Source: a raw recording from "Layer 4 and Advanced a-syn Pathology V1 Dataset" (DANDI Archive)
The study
Alpha-synuclein preformed fibrils, which seed Lewy-like aggregates, were injected into mouse primary visual cortex (V1), and neuronal calcium was imaged there in living mice, in layer 4 at 3-6 months and in a second mouse line at 11-13 months after injection.

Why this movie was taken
It is one of many runs collected to follow V1 activity after injection. This is a spontaneous run, without a stated stimulus, in Scnn1a-Cre:GCaMP8s mouse 1087, 6 months after injection; the file does not say whether it got fibrils or was a control. Two-photon imaging shows GCaMP8s, a calcium indicator mainly in layer 4 excitatory neurons, brighter when they fire; it does not label aggregates. Left: fluorescence, fixed contrast. Right: dF/F in the same field against each pixel's 30th percentile in this clip, black 0% to white +83%; fine speckle is noise, embossed edges are tissue motion. The clip is 150 frames over 59.6 s, from raw frames 138-737 of 3000 (10 Hz), 4 averaged per frame, so brief events are blurred. Frames were rigidly aligned and smoothed; bleaching was not corrected. Scale not recorded; the view may be rotated or mirrored.

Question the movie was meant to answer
Which cells in this field change in calcium signal during the run, when, and are the changes shared or separate?

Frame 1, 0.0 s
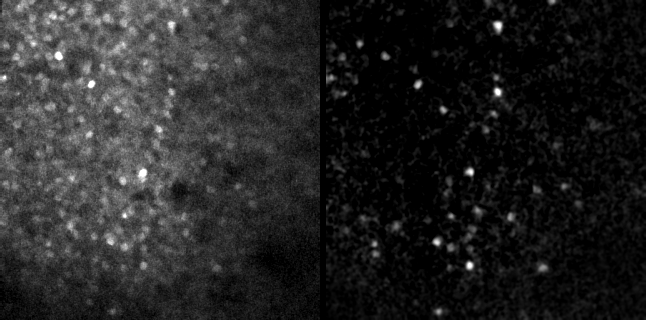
Layer 4 excitatory neurons of mouse V1 fill this field, each soma carrying GCaMP8s, which brightens when spikes open voltage-gated calcium channels and calcium enters. In healthy cortex these cells relay thalamic input to the upper layers and excite one another, while inhibitory interneurons, largely unlabelled here, restrain them. With no stated stimulus, firing should reflect ongoing thalamic and recurrent drive. In awake mice that drive can vary with arousal, but its link to movement depends on context: in darkness, V1 excitatory cells responded little to running, with similar results in layer 4 (PMC5030095). Alpha-synuclein aggregates could disturb synapses and excitability, but this animal's treatment is not given, so one clip cannot reveal their effect. It can show whether cells fire alone or together.

At the start the network is sparsely active. Perhaps two dozen scattered somata sit above their own low baseline, a handful strongly, while most visible cells stay near theirs. Active cells lie beside quiet ones, which argues against a uniform field-wide surge, though a single frame cannot show whether they began together. Resting brightness is a poor guide to activity: one strongly elevated neuron is only modest in raw fluorescence, whereas some bright somata show little change, perhaps from higher expression or resting calcium. Labelled cells thin out toward one side, probably through uneven expression, depth or optics; the dark gaps are probably blood vessels.

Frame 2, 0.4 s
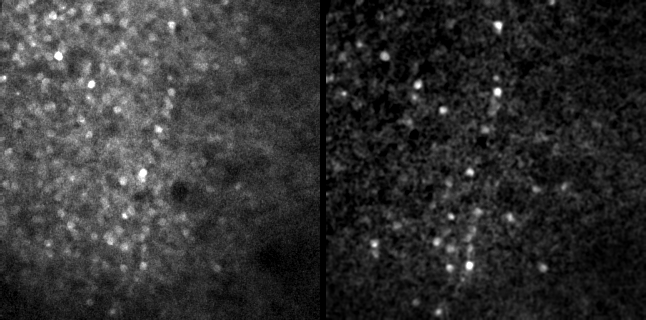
The layer 4 network now combines persistent, cell-specific activity with a weak rise shared across much of the field. Most neurons that were elevated 0.4 s ago remain so, which fits continued firing or calcium still being cleared and bound by GCaMP8s. Within that set the changes diverge: a soma beside the strongly active cell near the lower end of the labelled region rises about threefold from a weak elevation, probably through a burst of spikes, while the strong central neuron and another cell farther down stay almost level and only lose contrast as the signal around them rises. Neighbours therefore do not simply follow one common signal.

Between somata, dF/F rises faintly over a wide area. This may be calcium in the dendrites and axons of many neurons, driven by a shared thalamic or arousal-related input. However, at least one resting bright soma dims below its baseline as the background rises, so a small shift in focus could contribute. The rise is not yet evidence of synchronous firing.

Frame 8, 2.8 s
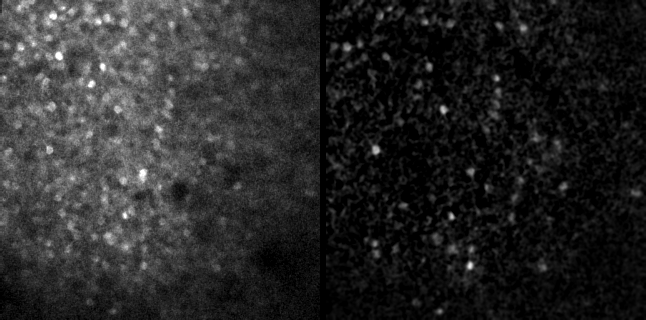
The layer 4 network passes activity from one scattered set of neurons to another rather than firing as a block. Several initially strong cells, including one at the top of the field, fade over about two seconds, probably because they fire less while calcium is pumped out. Meanwhile, two separated somata, one above the field's centre and one below, build to a peak around 1.2-1.6 s and then decline. Another soma lower in the labelled region peaks briefly near 0.8-1.2 s, and a cell only weakly raised since 0.8 s becomes strong at 2.4-2.8 s.

The strongly active lower neuron weakens but stays elevated throughout. GCaMP8s usually falls substantially within about a second of a brief burst, so this cell has probably kept firing.

The faint rise between somata falls by more than a third at 1.2 s, lingers through 2.4 s and is low only by 2.8 s. Individual cells brighten, peak and fade at different times within that span, so whether it was shared neuropil input or a focus shift, it does not set their timing.

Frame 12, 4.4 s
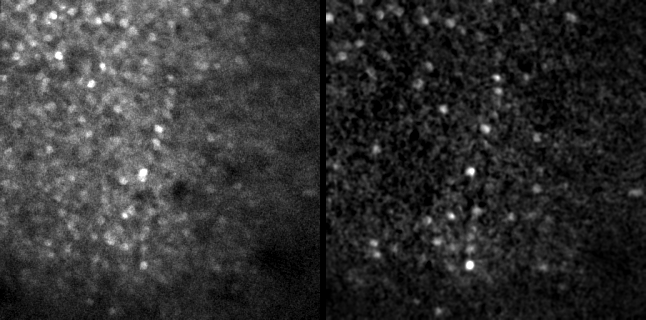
A small subset of layer 4 neurons now becomes active close together in time, while others nearby follow their own course. Between 3.6 and 4.0 s, the central soma jumps from a weak, steady elevation to a strong one, and a neuron above it, already modestly raised since 3.2 s, strengthens; both remain high at 4.4 s. Such steps suggest new bursts of spikes and calcium entry. Their timing could reflect shared thalamic or recurrent input, but one coincidence at 0.4 s resolution cannot separate that from chance.

The strong lower neuron had already recovered by 3.2 s and stays high, supporting renewed or continued firing rather than slow calcium clearance. A cell between it and the central neuron peaks around 3.6 s, then weakens as the central one climbs. Toward the sparsely active side of the central group, another soma fades from 2.8 to 3.6 s and recovers only weakly. Coactivation is therefore partial, not field-wide.

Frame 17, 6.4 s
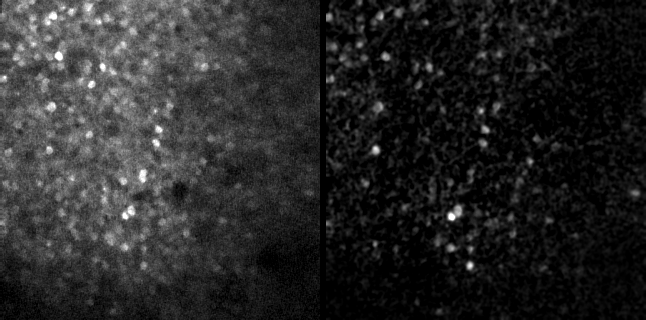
The layer 4 network hands activity on again, and the two neurons that rose together near 3.6-4.0 s now part ways. Both decline from their 4.4-4.8 s levels, but the central soma sinks to near baseline by 6.0 s, as expected when firing stops and calcium is cleared, whereas the one above it holds about two-thirds of its peak through 6.0-6.4 s, and two close neighbours brighten from 5.6 s. Their earlier coincidence therefore did not reflect lasting coupling.

The cell that had weakened after 3.6 s climbs through 5.2 s and stays high, probably through renewed firing. The soma touching it brightens slightly at 5.6 s and clearly only at 6.4 s, over a second later, far too long for a single synaptic delay. Another neuron, toward the densely labelled side, steps up at 5.6 s and persists. The strong lower neuron finally weakens by 6.4 s.

The signal between somata drops after 5.6 s while these cells stay bright. Shared neuropil activity may have waned, but a tissue shift could contribute.

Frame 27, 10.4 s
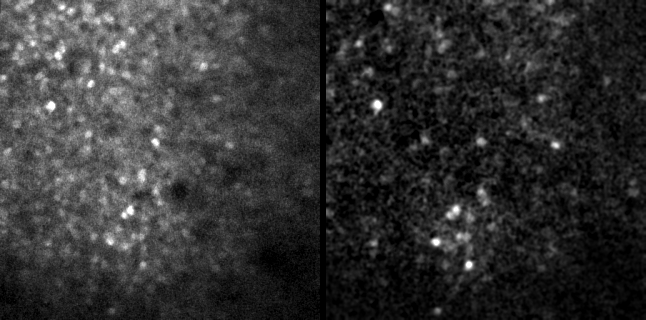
Layer 4 activity keeps moving between individual neurons, and touching cells keep partly separate schedules. In the touching pair, the member that led at 6.4 s fades through 9.2 s, as expected when firing slows and calcium is cleared, while its partner stays moderately active until 8.4 s; after a shared trough at 8.8-9.2 s both recover, and the partner is the stronger from 9.6 s. Distorted vessel edges at 9.2 s suggest a tissue shift, so that trough may be partly optical. The change of leader is less easily explained that way.

Just below the pair, a soma climbs from a weak elevation at 7.2 s to a peak at 8.4 s and stays high, probably through repeated bursts. The strong lower neuron declines to its lowest at 8.0 s and is strong again by 8.8-9.2 s. A cell toward the sparsely active side builds from 8.0 s and peaks at 10.4 s. One toward the densely labelled side, active earlier and nearly silent at 9.2 s, is clearly up again at 9.6 s and climbs to 10.4 s. Its return at 9.6 s matches the partner's, so shared input or refocusing may have helped these two, but the other cells began at different times.

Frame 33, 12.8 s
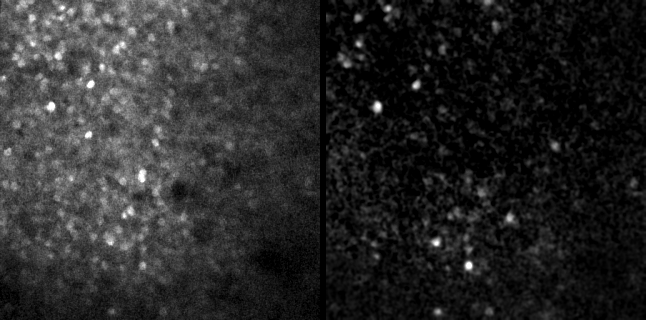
Layer 4 activity moves on again, with some neurons sustaining calcium while others hand over. The densely labelled-side cell that had climbed by 10.4 s stays high through 12.8 s, so it is probably still firing. The touching pair fades over the same period, and a soma near the centre falls to near baseline after 11.6 s, consistent with reduced firing and calcium clearance.

Two close neurons in the upper field diverge: one peaks at 11.2 s and declines, while the other climbs to its strongest at 12.8 s. Farther down, a quiet neuron switches on at 12.0 s and stays active. Neither proximity nor a single trigger explains these timings.

Several bright somata regain only their usual brightness just after 10.4 s, suggesting that frame was slightly out of focus; the later changes are harder to attribute to that. By 12.8 s, signal between somata drops mainly in the upper field. That could be waning neuropil activity or uneven tissue movement, but strongly active cells persist there.

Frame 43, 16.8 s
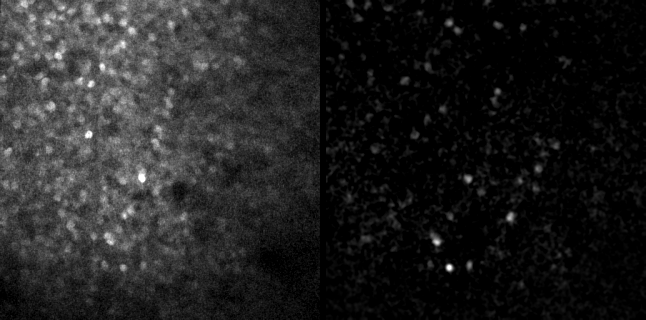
Near the lower end of the labelled region, layer 4 activity passes between two close neurons. One is strong at 12.8 s, dips and partly recovers, and is weak by 16.8 s as its firing probably slows and calcium is cleared. Its neighbour, near baseline at 12.8 s, is clearly up by 13.2 s, dips at 14.8 s, then overtakes it at 15.6 s and is the strongest cell in the field by 16.8 s. In the upper field, the neuron that was strongest at 12.8 s loses about two-fifths of its signal by 13.6 s, just as another close by peaks and then fades. Toward the sparsely labelled side, a small cluster brightens around 13.2-14.4 s and weakens by 16.8 s, while a cell farther down stays strong until 16.0 s.

Several separate cells and the signal between them drop together at 14.8-15.2 s, return at 15.6 s, and drop again at 16.8 s. Falling shared input could do this, but a cell above the lower pair looks elongated in both dips, suggesting a focus shift. The newly strong neuron stays bright through the second dip, so its rise probably reflects its own firing.

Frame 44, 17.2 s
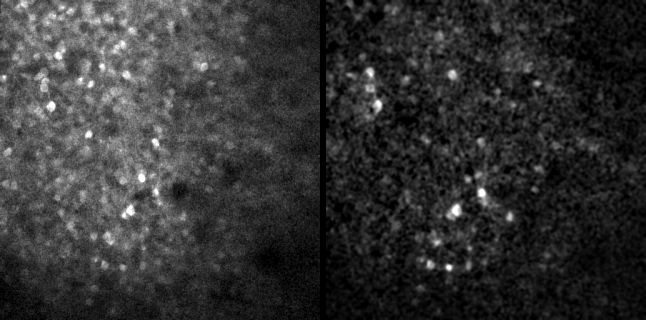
A scattered subset of layer 4 neurons becomes active within the same 0.4 s, the largest joint onset so far. Three close somata toward the densely labelled side, one in the upper field and two below the centre rise well above their own baselines, probably as bursts of spikes admit calcium. The signal between somata also rises broadly, which would fit shared thalamic, recurrent or arousal-related input reaching many dendrites and axons.

The tissue probably also moves back into focus: one soma that was faint at 16.8 s becomes bright in raw fluorescence yet is only slightly above its baseline. Refocusing could therefore sharpen the apparent synchrony, though it less easily explains the strongest rises.

Recruitment remains selective. A soma near the centre and the neuron that was strongest at 16.8 s stay level, standing out less only because the signal around them rises, while a cell beside the latter brightens. Whether the newly active cells stay high will help separate firing from focus.

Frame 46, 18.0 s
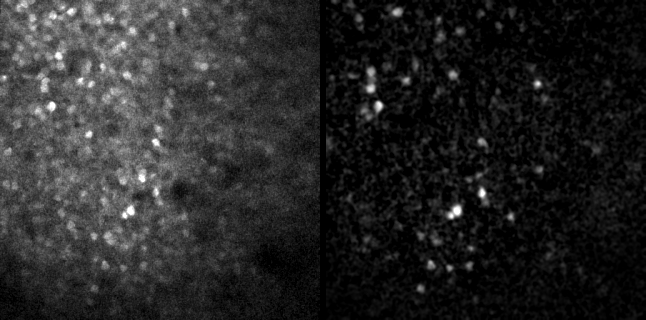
The network reaches a broad peak at 17.6 s, with signal between somata at its highest so far and more cells elevated than at any earlier moment, before most of the shared part is lost. The neurons recruited at 17.2 s mostly stay active, which favours real firing over a brief return to focus. All three somata toward the densely labelled side remain high through 18.0 s, and the middle one strengthens at 17.6 s. The two below the centre also persist, probably through further spikes, though lingering calcium from a larger burst could contribute.

The group does not move as one. The upper-field soma peaks at 17.6 s and then weakens, a lower neuron fades from its 17.2 s peak, and another near the lower edge switches on only at 17.6 s. One toward the sparsely labelled side rises through 17.6 s and holds. A shared input may have helped start the episode, but each cell follows its own course.

Signal between somata collapses within 0.4 s of the peak. Waning neuropil input is possible, but some bright somata also dim in raw fluorescence, so the focus has probably shifted again.

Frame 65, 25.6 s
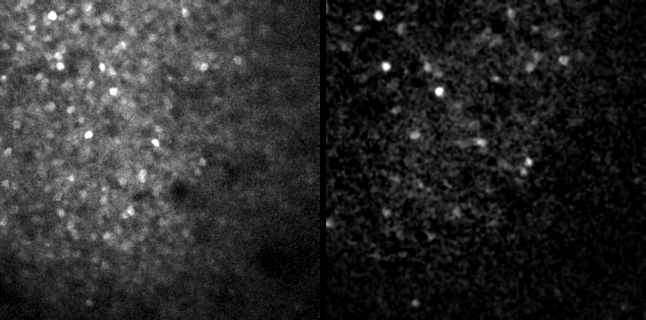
The layer 4 network falls nearly quiet, and the lower labelled region, among the busiest until now, drops out of activity. The cells recruited near 17.2 s roughly halve by 19.2 s and are mostly gone by 20.4 s, while two upper-field somata brighten strongly at 19.6-20.0 s and then fade. By 21.2-22.4 s almost no soma stands above baseline, as expected when firing stops and calcium is cleared. Usually bright somata also blur and dim at 21.6 s, so a focus shift deepens the lull. By 23.2 s they are sharp again, yet the lower cells stay near baseline through 25.2 s. Reduced input to them is possible, but resting somata also change slightly in appearance across the lull, so a lasting small change of imaging plane could contribute.

Recovery is staggered and mainly in the upper field. At 23.2 s a soma at the top of the densely labelled region is already elevated, and one lower down is briefly strong before weakening. By 24.4 s the top soma and two others in the upper field are strongly active, and all three stay high at 25.6 s, suggesting continued firing. Two close somata toward the sparsely labelled side strengthen.

Signal between somata rises broadly only at 25.6 s, after these onsets, so it probably did not trigger them.

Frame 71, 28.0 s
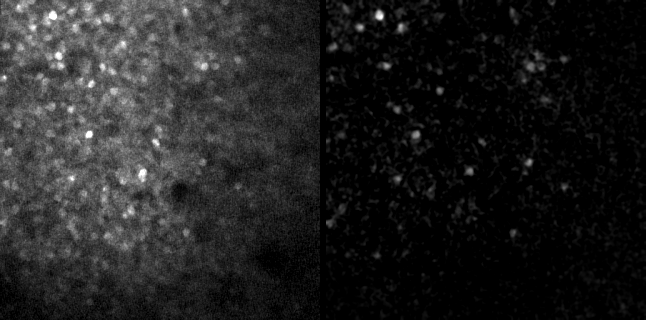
The three strongly active upper-field neurons now separate, so their shared active period did not bind them to a common end. The one on the densely labelled side weakens first, from 26.4 s. The one nearer the centre stays strong through 26.8 s and then fades steadily to a weak signal by 28.0 s, probably because its firing slows or stops and calcium is cleared. The top soma remains high, which over this many seconds most likely requires continued spiking.

Other cells join late. A soma below the centre emerges at 27.6-28.0 s, and two near the top soma stand out clearly by 28.0 s. The central soma, by contrast, is nearly lost at 28.0 s, so one network-wide rise or fall does not fit.

The broad signal between somata drops by 26.0 s while the strongest cells stay bright, further evidence that it does not set their activity. Its low level at 28.0 s could reflect quieter neuropil or a small focus shift.

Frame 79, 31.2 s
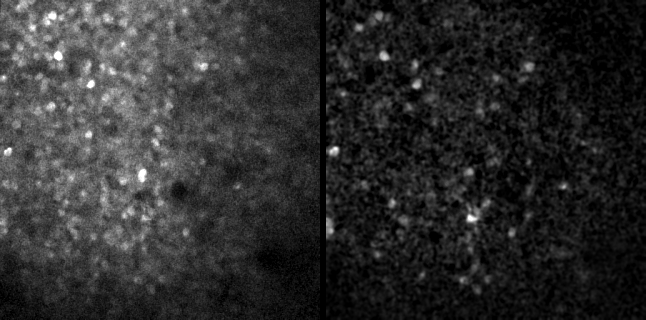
The layer 4 network quiets almost to silence and then reactivates through a different set of neurons. The top soma loses about half its signal by 29.2 s as its firing probably slows, while a soma below the centre strengthens at 28.4 s and stays high through 30.0 s, when hardly any other cell does. Such selective, sustained calcium suggests continued spiking. The deepest point, at 30.0 s, is a one-frame dip across the whole field, so part of it may be optical.

By 30.8 s, signal between somata rises broadly as separate cells brighten: one in the upper field, one at the edge of the densely labelled side, and one below the sustained cell, which is the strongest by 31.2 s. Unlike at 25.6 s, the two rises cannot be put in order here, so shared thalamic, recurrent or arousal-related input could drive both. The sustained cell dips at 30.8 s and recovers by 31.2 s, so recruitment is not uniform.

Some resting somata blur or dim at 31.2 s, so a focus shift may inflate the broad rise. Fine extensions beside the strongest cell could be dendrites or motion edges.

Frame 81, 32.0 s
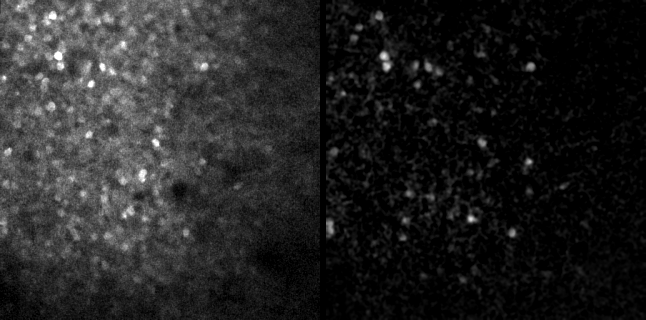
The layer 4 network keeps recruiting neurons one by one even as the shared signal between somata collapses. In the upper field, a soma touching an already active cell switches on by 31.6 s and holds at 32.0 s, and a close pair nearby becomes clear only at 32.0 s. Two other cells, one above the centre and one toward the sparsely labelled side, also emerge at 31.6 s and stay up, probably through spike bursts.

Other cells leave: the edge soma of the densely labelled side fades over 0.8 s, and an upper-field neuron weakens, at a pace consistent with calcium clearance once firing slows. The strongest lower cell persists through 31.6 s, then declines.

Signal between somata is high until 31.6 s and drops at 32.0 s while the new cells remain bright. Waning neuropil input or a focus shift could explain that drop. The fine extensions beside the strongest cell vanish by 31.6 s while its soma stays bright, so they were more likely motion edges than dendrites.

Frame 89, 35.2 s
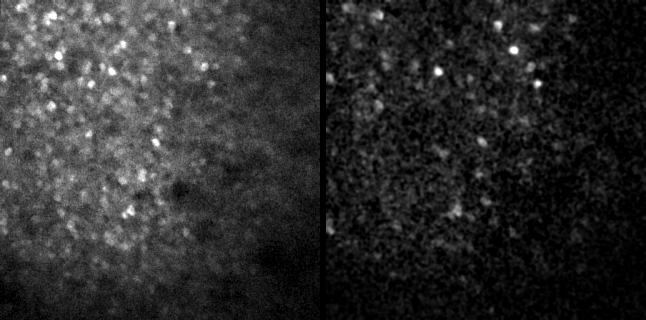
The layer 4 network moves its strongest activity to a new set of upper-field neurons, mostly toward the sparsely labelled side. One member of the close pair that emerged at 32.0 s stays weak through 33.6 s, jumps to strong by 34.0 s and holds through 35.2 s, probably as repeated spike bursts admit calcium. Its neighbour fades, so proximity again fails to predict timing.

Three neurons farther toward the sparse side follow: one is rising by 34.0 s and becomes very strong by 35.2 s, another is high by 34.8 s, and the third strengthens last.

Meanwhile, the touching pair separates: one member weakens gradually, while the other is nearly gone by 34.4 s and returns partly at 35.2 s. The lower cells active at 32.0 s mostly fade, consistent with less firing and calcium clearance. A central soma keeps a moderate elevation.

Signal between somata rises briefly at 32.8-33.2 s without recruiting the new group, then builds again toward 35.2 s as that group strengthens. Shared input may support this second rise, though tissue movement could contribute.

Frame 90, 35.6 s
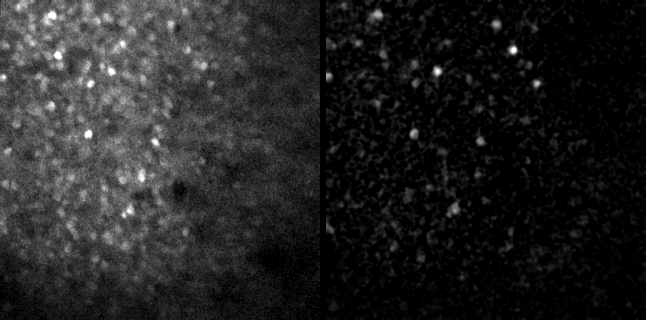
The layer 4 network recruits one more neuron just as the signal between somata falls, so this cell's activity departs from the shared trend. A soma between the central cell and the densely labelled side, near its baseline at 35.2 s, is clearly elevated 0.4 s later and also brightens in raw fluorescence, probably because a spike burst opened calcium channels. Refocusing alone is a weaker explanation, since several other bright somata dim slightly, though uneven tissue movement could add to the step.

The upper-field neurons stay active but decline unevenly. The two strongest lose less than a fifth; toward the sparsely labelled side, one loses about a quarter and another nearly half, partly because the surrounding signal falls. This fits continued firing in some and calcium being cleared in others. The central soma holds a moderate level.

The broad signal that built toward 35.2 s did not last. Waning neuropil activity or a focus shift could explain its loss, and this weakens the case that sustained shared input was supporting the upper-field group.

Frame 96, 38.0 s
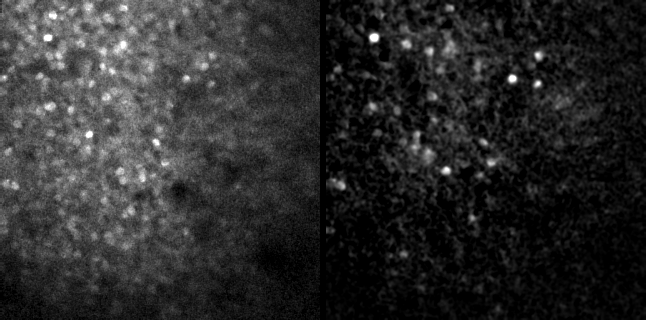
Layer 4 goes through a brief lull and then recruits a new set of neurons as the signal between somata rises again. From 35.6 to 36.4 s most of the active upper-field cells weaken, as expected when firing slows and calcium is cleared. At 36.8 s neuropil signal rises broadly, and in the same 0.4 s a neuron near the sparsely labelled side starts a climb to very strong by 37.2 s while a densely labelled upper cell jumps and fades. At this resolution the shared rise and these onsets cannot be put in order. Others follow: another in the densely labelled upper field becomes strong by 37.6 s, and one below the centre clearly only at 38.0 s. Shared thalamic, recurrent or arousal-related input may therefore have helped, but the later onsets suggest that each cell crossed its firing threshold separately.

Another sparse-side neuron stays active throughout and strengthens around 36.8-37.2 s, probably with renewed spikes. The soma that stepped up at 35.6 s is still moderately raised at 38.0 s.

Later, neuropil signal persists mainly in the upper and central field. Several usually bright somata dim by 38.0 s, so a focus shift could contribute to that pattern, though less easily to the strong, selective rises.

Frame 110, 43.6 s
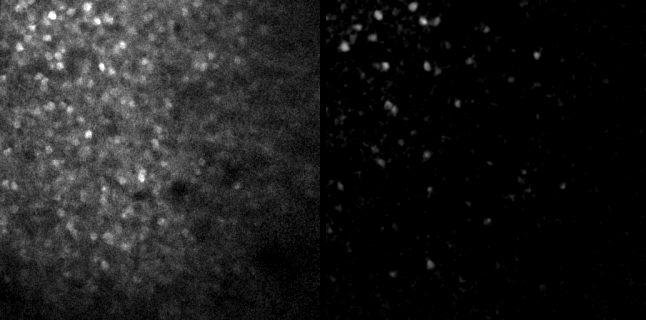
Layer 4 activity shifts from the upper, sparse-side and central neurons to a modestly active group at the top of the densely labelled region. The cells recruited near 38.0 s leave one by one: the soma below the centre falls to less than half its peak by 40.0 s, one sparse-side neuron weakens while its neighbour stays strong to 40.0 s, and the densely labelled upper cell lasts until 41.2 s, probably with continued spiking. Near the centre, one soma is bright at 38.8 s and weak by 40.0 s, when a close neighbour peaks.

Signal between somata reaches a low at 40.4 s and rises broadly at 41.2 s, and several cells of the top group brighten in that same 0.4 s. Shared input could recruit them, though refocusing may add, since usually bright somata sharpen around then. The top group persists to 43.6 s after the broad signal has eased, which favours its own continued firing. Three separate cells elevated at 42.8 s weaken or fade within 0.8 s.

At 43.6 s the signal between somata collapses, even across the sparse side. Neuropil activity may wane, but so broad a loss could include an optical drop that also mutes the somata.

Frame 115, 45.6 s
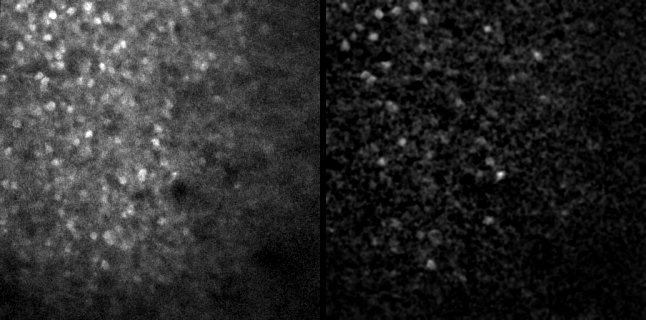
A layer 4 neuron beside a dark gap, probably a vessel, switches on over 0.4 s: it is weak at 44.0 s and strong at 44.4 s. It falls to about half at 44.8-45.2 s and is strong again at 45.6 s. Two spike bursts opening calcium channels are a likely cause, but the fall and return follow the whole field, so focus may exaggerate them. Its first rise comes as the signal between somata is already declining, and it stays elevated when that signal nearly vanishes at 45.2 s. A soma nearer the field's centre emerges at 44.8 s, dips with the field and returns, while a close pair toward the densely labelled side becomes clear only at 45.6 s.

Other cells leave. A sparse-side neuron rises at 44.0 s and fades over about a second, as expected after a brief burst. The top group weakens but remains active.

The collapse at 43.6 s reverses within 0.4 s, and the broad signal rebounds again at 45.6 s. A lower soma dims and returns with it at 44.8-45.6 s, so focus shifts may contribute as well as shared input.

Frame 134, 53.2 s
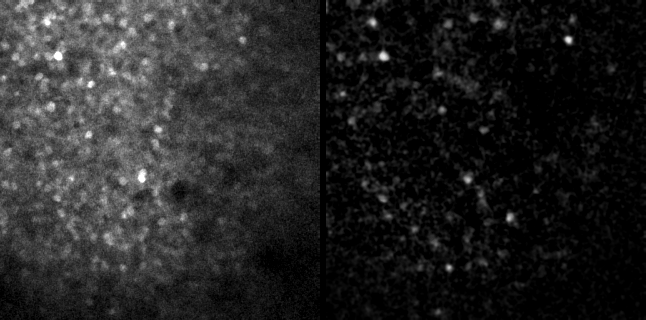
The layer 4 network quiets, then several neurons that were active early in the clip come back. By 46.8 s the signal between somata has collapsed and the neuron beside the dark gap has faded, while one soma toward the densely labelled side stays elevated through 48.0 s, probably by continued firing.

The lower field, mostly quiet since about 21 s, regains two strong cells: both emerge by 48.0 s and are strong at 49.6 s. By then a soma above the centre, weak until 48.8 s, has surged, and several upper-field neurons, including the top one from the start, are also strong. A return of the same input could explain this, but resting somata also regain part of their earlier appearance near 47-48 s, so the imaging plane may have shifted back. Endings differ: the soma above the centre is weak by 52.0 s, as expected once firing slows and calcium is cleared, whereas one lower cell remains elevated at 53.2 s.

Meanwhile, a densely labelled upper neuron becomes strong by 51.2 s and a sparse-side one follows, peaking at 52.4 s and still high at 53.2 s. A touching pair near the dark gap rises, weakens and rises again, though small tissue shifts could contribute.

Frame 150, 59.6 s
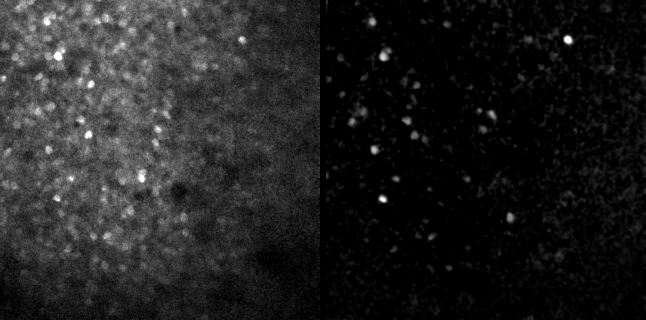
The layer 4 network ends the clip still rotating its activity, with a new cluster recruited as a lower group drops out. A cell near the lower edge stays strong from 53.6 to 56.0 s and is nearly gone by 58.4 s, while a soma near the centre stays strong through 57.6 s before fading, consistent with slowed firing and calcium clearance. In the densely labelled region, one neuron switches on by 56.4 s and several neighbours join at 57.6 s, but another becomes strong only at 58.4 s and persists. Another neuron, above the centre, switches on by 55.2 s, stays strong through 58.4 s with a dip at 56.4 s, and then weakens.

Two distant cells, one sparse-side and one toward the dense side, both dip near 56.4 and 58.4-58.8 s and are strong at 59.6 s. Shared input or focus shifts could align them, though they differed at 53.2-54.4 s.

The broad signal surges at 55.2 s and is low by 59.6 s, yet these two cells are strong at both times, so it does not set their level. Across the clip, overlap is partial and cell-specific timing dominates; what this owes to treatment cannot be told.

